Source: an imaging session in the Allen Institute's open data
# Somatostatin cells that follow the picture, and a few that fill the gaps

Somatostatin (Sst) interneurons are usually described as cells that become active when the visual cortex is strongly driven. In this mouse most of them did. Forty of 67 cells were almost silent in front of a grey screen, answered familiar flashed pictures modestly, and were intensely active during a film. Eight others did the reverse. They were active on the grey screen, were turned down by each picture, and climbed higher when an expected picture failed to appear. That pattern is best known from VIP interneurons, the cells that normally oppose Sst cells. Here it appeared within the Sst-labelled population, in two visual areas at once.

The majority held a second surprise. When the picture changed, their response grew mainly on the second flash of the new picture, after the mouse would already have answered.

## The circuit and the experiment

Other work has established the basic wiring. Sst cells in the upper cortical layers gather excitation from nearby pyramidal neurons and return inhibition to their dendrites. The synapses that excite Sst cells facilitate, so sustained input recruits them better than brief input. Sst and VIP cells inhibit each other and have complementary preferences, Sst cells for strong stimuli and VIP cells for weak ones (Millman and colleagues, eLife, 2020).

In this Allen Institute session, a seven-month-old female mouse carried the calcium indicator GCaMP6f in cells marked by the Sst gene. Thirty-four cells in primary visual cortex (V1) and 33 in the neighbouring lateral area (LM) were imaged together about 11 times a second, in seven planes at nominal depths of 75 to 300 µm. Activity is given as percent brightening above a cell's resting fluorescence. It is an indirect measure of firing.

For an hour, one of eight natural pictures flashed for a quarter of a second every three quarters of a second. The mouse earned water by licking when the picture changed. She knew these pictures from 67 earlier sessions, so a "new" picture here is only different from the last. On 164 occasions a flash was omitted, something she had met in only two earlier sessions. Five minutes of grey screen came before and after the task, followed by ten repeats of a 30-second film.

She worked for about half the hour, flagging towards the end. In the first 30 minutes she reported 53 of 97 changes, typically 0.46 seconds after the change, and also made many premature licks. In the last 30 minutes she reported none of 174. The second half therefore shows the same circuit seeing the same pictures without licking or reward.

## Most cells are quiet on grey and busiest in the film

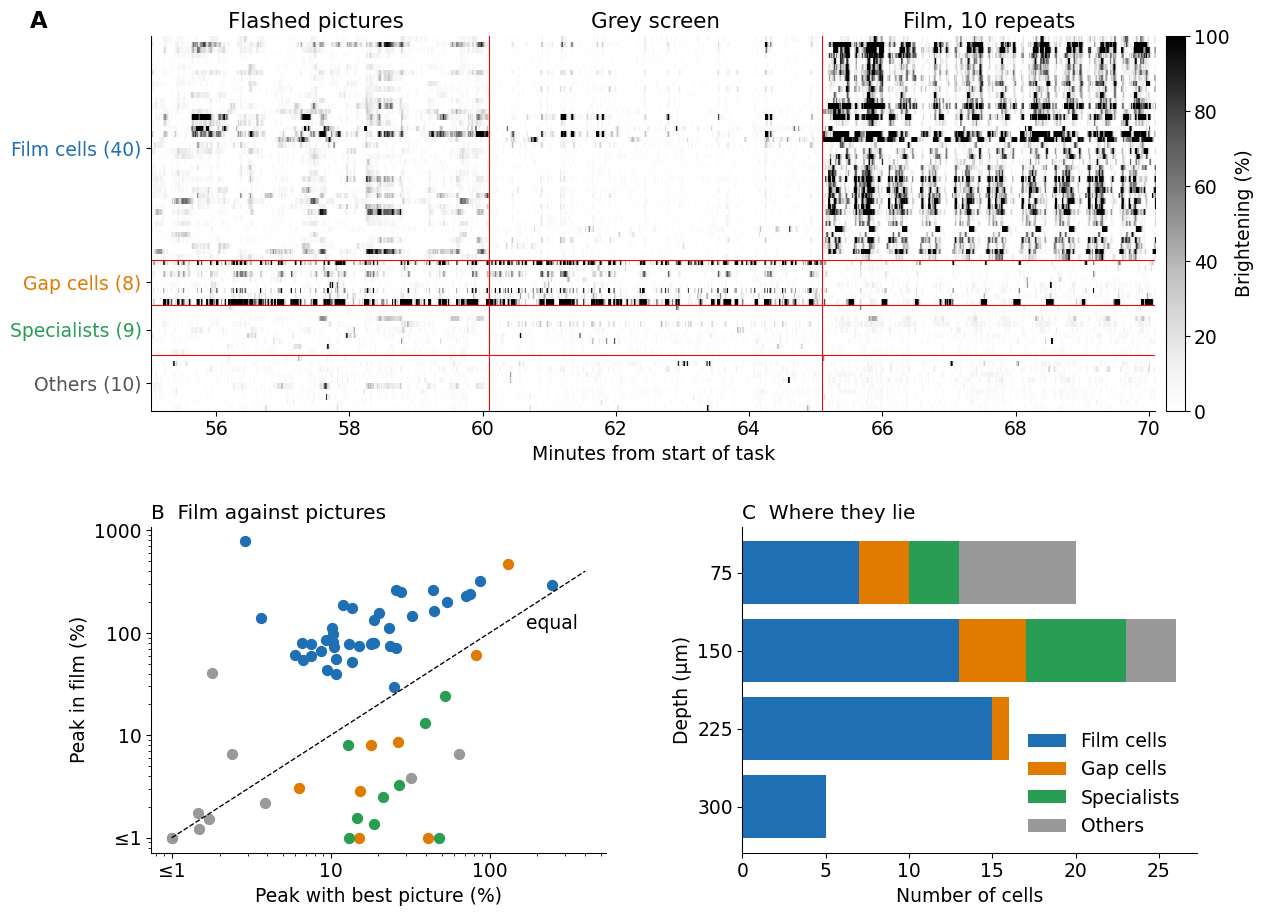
The figure shows every cell during the last 15 minutes (A), its peak activity with film and pictures (B), and its depth (C). For gap cells, described below, the picture peak falls between flashes. The group names describe activity and are not established cell types.

The 40 "film cells" are those with a sizeable, repeatable response to the film. They averaged 1% brightening on the grey screen, 7% during the flashed pictures and 35% during the film. The typical cell peaked at 83% at its best film moment and at 14% for its best picture. One LM cell all but ignored the pictures, at 3%, yet became nearly nine times brighter during one passage of the film. These responses were dependable, with a median correlation of 0.75 between single repeats.

The film also aroused the mouse, which explains part of the difference. With the mouse still and her pupil at a similar width, a rough guide because it also follows light, film cells averaged 28% in the film and 9% during flashes. That threefold ratio is about what one would expect from pictures that fill the screen only a third of the time. Calcium also builds up during sustained firing. So the result need not imply a taste for motion or novelty. The simplest reading is that these cells report continuing local excitation, and that brief flashes use only a small part of their range.

Film cells were not all alike. Two in the same area followed the film with an average correlation of 0.33, against 0.14 for a V1 cell and an LM cell. Around 23 seconds into the film, the V1 cells were strongly active while the LM cells were nearly silent. The two imaged patches may simply have looked at different parts of the screen.

## Eight cells are active in the gaps

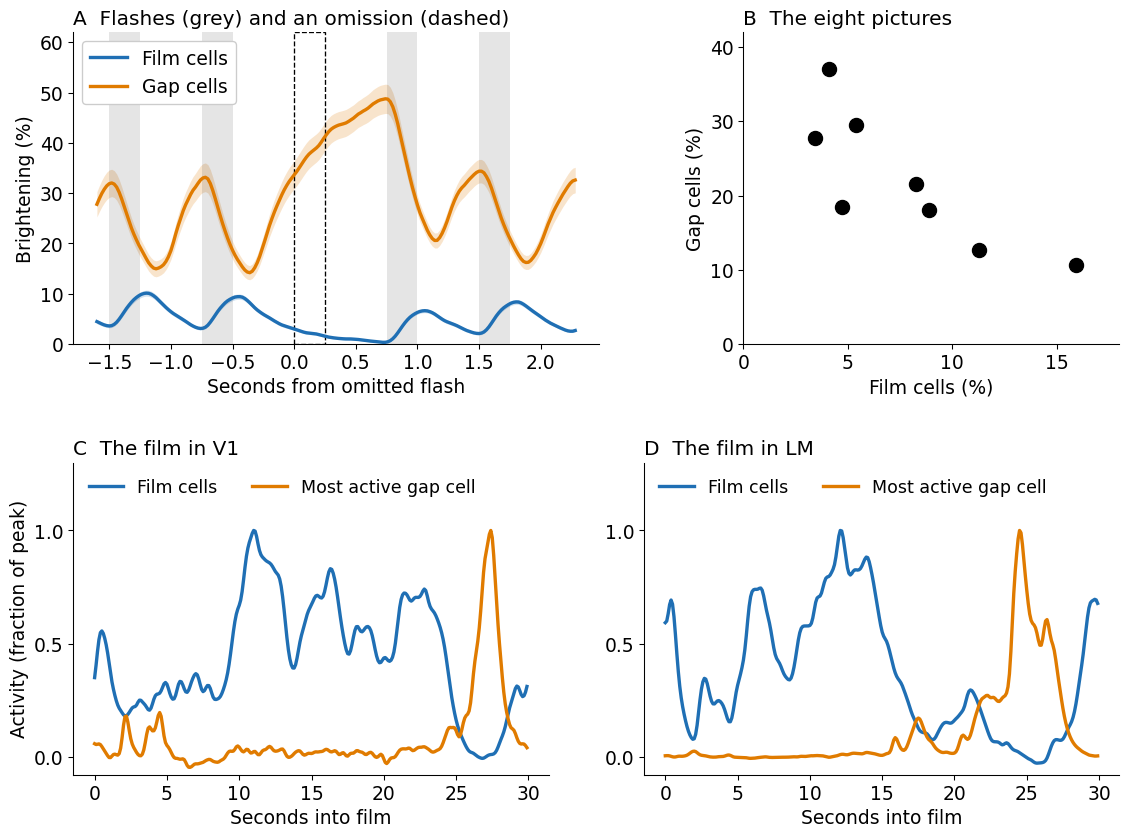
Six cells in V1 and two in LM ran in opposite phase to the majority (A). These "gap cells" were brightest just as a picture appeared. They then dimmed, reached a low point about 0.39 seconds after its onset, and climbed again through the grey interval. Film cells peaked at 0.32 seconds, close to that low point.

When a flash was omitted, their average kept climbing until the next picture cut it off. Gap cells averaged 46% during an omission, against 24% over the same interval after a real flash. Two bright cells supplied over half of that signal, but the typical cell also doubled, from 14% to 28%. All eight showed the effect in both halves of the hour. Film cells meanwhile sank to about 1%.

It is tempting to call this a signal of violated expectation, but much of it needs no expectation. Seven of the eight most active cells on the long grey screens were gap cells, although three had faded almost to silence by the second screen. In five of the eight, estimated firing had already come near its peak by the time the missing flash was due.

Omissions did carry them beyond their blank-screen level. Early in the task they reached 59% by the end of an omission, against 38% expected on plain grey at the same pupil width. In the last 15 minutes, long after the mouse had quit, they reached 39% against about 28%, with seven of the eight above their grey level. About two thirds of the omission activity is thus what these cells do on a blank screen. The rest could reflect expectation, or simply a rebound from suppression by the last picture.

VIP cells in this same task are suppressed by familiar pictures and ramp up through omissions (Garrett and colleagues, eLife, 2020). The gap cells resemble them. They could be an Sst subtype that shares the inputs of VIP cells, or other neurons labelled by mistake. This mouse line does label some non-Sst cells, although the documented ones are fast-spiking parvalbumin cells, about 3% of labelled cells in upper V1 (Hu and colleagues, Frontiers in Neural Circuits, 2013). Activity alone cannot settle their identity. One of the eight looks like a stretch of dendrite or axon and may belong to another, so there may be only seven.

## What drives one group quiets the other

The opposition went beyond the rhythm of the flashes. Pictures that drove the film cells most left the gap cells least active (B above). Across the eight pictures the correlation was −0.81, a strength that chance would give about once in 100 tries. It was negative in both V1 and LM, and for seven of the eight gap cells.

The film provided an independent test. Gap cells fell from 25% on the preceding grey screen to 9%, even though the pupil widened, which otherwise went with more activity. All five that were still active fell. But the film contains a lull, about 24 to 28 seconds in, when the film cells fall silent. The most active gap cell in each area came on during that lull (C and D). The LM cell peaked at 24.5 seconds and the V1 cell at 27.4 seconds, matching the order in which the film cells of the two areas went quiet. This lull is part of a running film, so these two cells need neither a wholly blank screen nor a missing flash. They seem to signal that local visual drive is low.

An obvious guess is that film cells inhibit gap cells. One observation counts against a strong direct link. Across repeats of the same picture, a larger film-cell response did not come with less gap-cell activity. The two rose together, with a correlation of 0.41, which fell to 0.04 once pupil and running were accounted for. Both groups may instead be steered, in opposite directions, by a common visual input.

## The response to a new picture builds one flash late

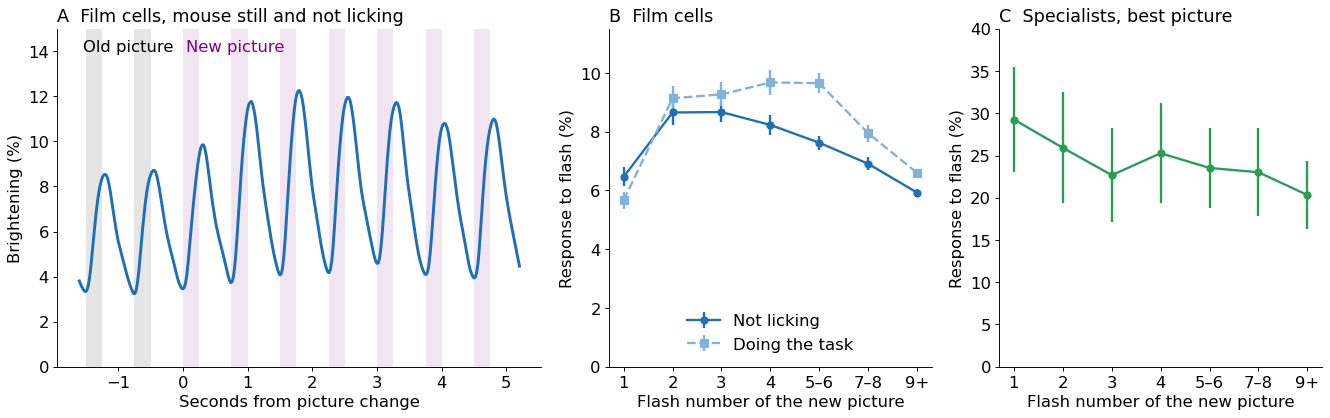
Many visual neurons respond most to the first appearance of a stimulus and then adapt. Film cells did not (A and B). Allowing for calcium left over from the previous flash, their response to the first flash of a new picture was only 9% larger than to a long-repeated picture, a difference within the uncertainty. The second flash drew a response 34% larger than the first (95% interval 17 to 53%). It also reached half height sooner, at about 130 rather than 150 milliseconds. Responses then declined, losing about a third by the ninth and later flashes.

These numbers come from the half hour when the mouse had stopped licking, and from moments when she was still. Her pupil was the same size on both flashes, so neither reward nor arousal explains the growth. It appeared in 33 of the 40 cells and was equal in V1 and LM. While she was working it was larger, at 61%, but reward and a widening pupil then often followed the change.

The indicator could exaggerate this effect, because it brightens more readily when some calcium is already present. Yet the second response was still 22% larger when both flashes began from near rest. A more selective group of cells, described below, showed no such growth on average (C).

The build-up also seemed short-lived. After one omitted flash, the next film-cell response was 29% smaller than usual, although this estimate depends on the allowance for leftover calcium.

Facilitating synapses are a plausible cause. A new picture recruits a fresh set of pyramidal neurons, whose synapses onto Sst cells have not yet been primed. One flash would prime them, and slower adaptation of the pyramidal neurons would then wear the response down. A brief burst of inhibition at the change could produce the same pattern. A related delay is known from passive viewing, where the signatures of a familiar stimulus, including greater Sst activity, develop over the first seconds (Hayden and colleagues, Journal of Neuroscience, 2021).

Whatever the cause, the extra activity begins three quarters of a second after the change, later than the mouse's typical lick. It cannot be what tells her that the picture changed. It might instead let a new picture through once before dendritic inhibition strengthens.

## The shallow planes hold specialists and near-silent cells

At 225 and 300 µm, 20 of 21 cells were film cells. At 75 and 150 µm, only 20 of 46 were. The shallow planes held seven of the eight gap cells and all the remaining cells.

Nine of these were specialists, each answering essentially one picture. Their second-best picture typically evoked 11% of the best response, compared with 79% in film cells, although two film cells were just as selective. Between them the nine preferred seven of the eight pictures, and eight kept the same favourite in both halves of the hour. They typically peaked at 21% for that picture and only 3% anywhere in the film. Their average response was greatest on the first flash and about 30% smaller after long repetition. Two further cells answered several pictures but hardly responded to the film.

Another eight cells, 12% of the sample, gave under 5% to every picture and no consistent response to the film. Six lay at 75 µm. They were alive, since each produced at least one clear calcium transient that roughly doubled its brightness or more. Their preferred stimulus may never have been shown.

Broad tuning suits a cell that pools many pyramidal inputs. The specialists may pool only a few, or may not be typical Sst interneurons at all. Sst cells in upper V1 do include several molecular types, but one study found that these differed in their dependence on brain state and not detectably in their visual responses (Bugeon and colleagues, Nature, 2022). Part of the depth difference could also be selection, because rarely active cells are harder to find in the dimmer deep planes.

## Arousal amplifies one group and activates the other

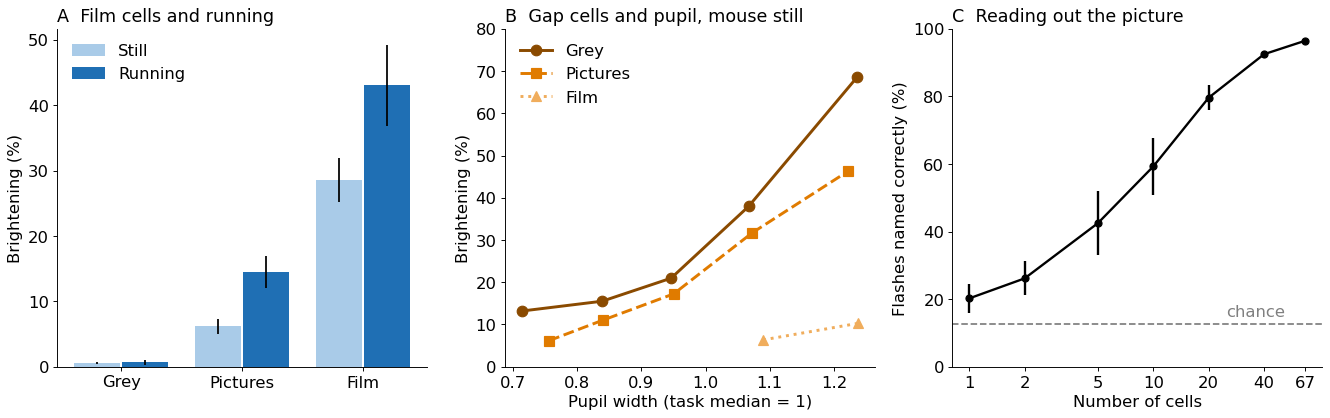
Running doubled the film cells' response to a flash, with an increase in 39 of 40 cells. Much of this may be arousal, since in the still mouse the response also nearly doubled from a narrow to a wide pupil. Running raised their film activity from 29% to 43%. On the grey screen it had no detectable effect, leaving them at 0.7% against 0.6% at rest (A). Only 15 seconds of running occurred on grey, but this flat result also argues against brain movement as the source of the increases. It agrees with reports that running boosts Sst cells mainly when there is something to see (Pakan and colleagues, eLife, 2016; Dipoppa and colleagues, Neuron, 2018).

Gap cells needed no stimulus. With the mouse still before a grey screen, their activity rose about fivefold from the narrowest to the widest pupil (B). Their combined signal correlated with pupil width at 0.63 and 0.66 in the two grey periods. The combined film cells followed it more loosely, at 0.44 and 0.27, and reached only about 3% brightening at the widest pupil. Gap cells in V1 and LM fluctuated together, and some of this coupling remained after pupil and movement were accounted for. The brief running on grey divided them, raising four and lowering four.

During the task, the eight gap cells predicted 40% of the variation in pupil width. Eight random film cells predicted about a quarter, though all forty did as well as the gap cells. A widely broadcast arousal signal, such as acetylcholine, could excite gap cells directly while mainly amplifying the visual input to film cells. No such signal was measured here.

## The cells keep reporting the picture after the mouse quits

These cells were far from uniform in what they reported. Sixty-two of the 67 distinguished among the pictures to some degree. On flashes not used to train the readout, one random cell named the picture 20% of the time, against a chance level of 12.5%. Ten cells reached 59%, twenty reached 80%, and all 67 reached 96.5% (C above). Ten film cells could identify which second of the film was playing 75% of the time, and all forty did so 93% of the time.

The cells also differed in speed. Among 49 with a clear response, the median time to half height for the best picture was about 130 milliseconds, and the middle half spanned 90 to 175. Three cells took more than 300 milliseconds, by which time the picture had gone. The order held across separate sets of flashes, with a correlation of 0.84. Among film cells it carried over only weakly from one picture to another, at about 0.3, so timing depends on the picture as well as the cell. Film cells took 133 milliseconds in V1 and 127 in LM, though a V1 lead of ten milliseconds could have been missed.

When the mouse stopped working, this picture signal barely changed. Accuracy was 96.6% before and 96.5% after. The film cells' average flash response changed by 1%, although that hides a 10% fall in V1 and a 23% rise in LM.

Even the first flash of a new picture was registered whether or not she answered. Once lingering calcium from the old picture was allowed for, it was named correctly on 96% of reported changes, 88% of changes missed while working, and 91% of changes after she quit. These differences are within chance. Her failure to respond was not a loss of the picture signal in these cells.

## How far this goes

This is one session in one mouse, and the groups were drawn after seeing the data. The focus drifted, changing resting brightness by more than about a quarter in 14 cells, so comparisons of early with late activity are the least secure. The contrasts between neighbouring flashes do not suffer from this. The main differences also survived stronger or weaker removal of the background glow from surrounding fibres.

Within those limits, a single genetic label covered cells with opposite habits. Most were active while there was something to see, while a few were active when visual drive lapsed and the animal was alert. If both groups are inhibitory, the pauses between pictures do not release the cortex from their inhibition altogether. They pass it to a different set of cells.

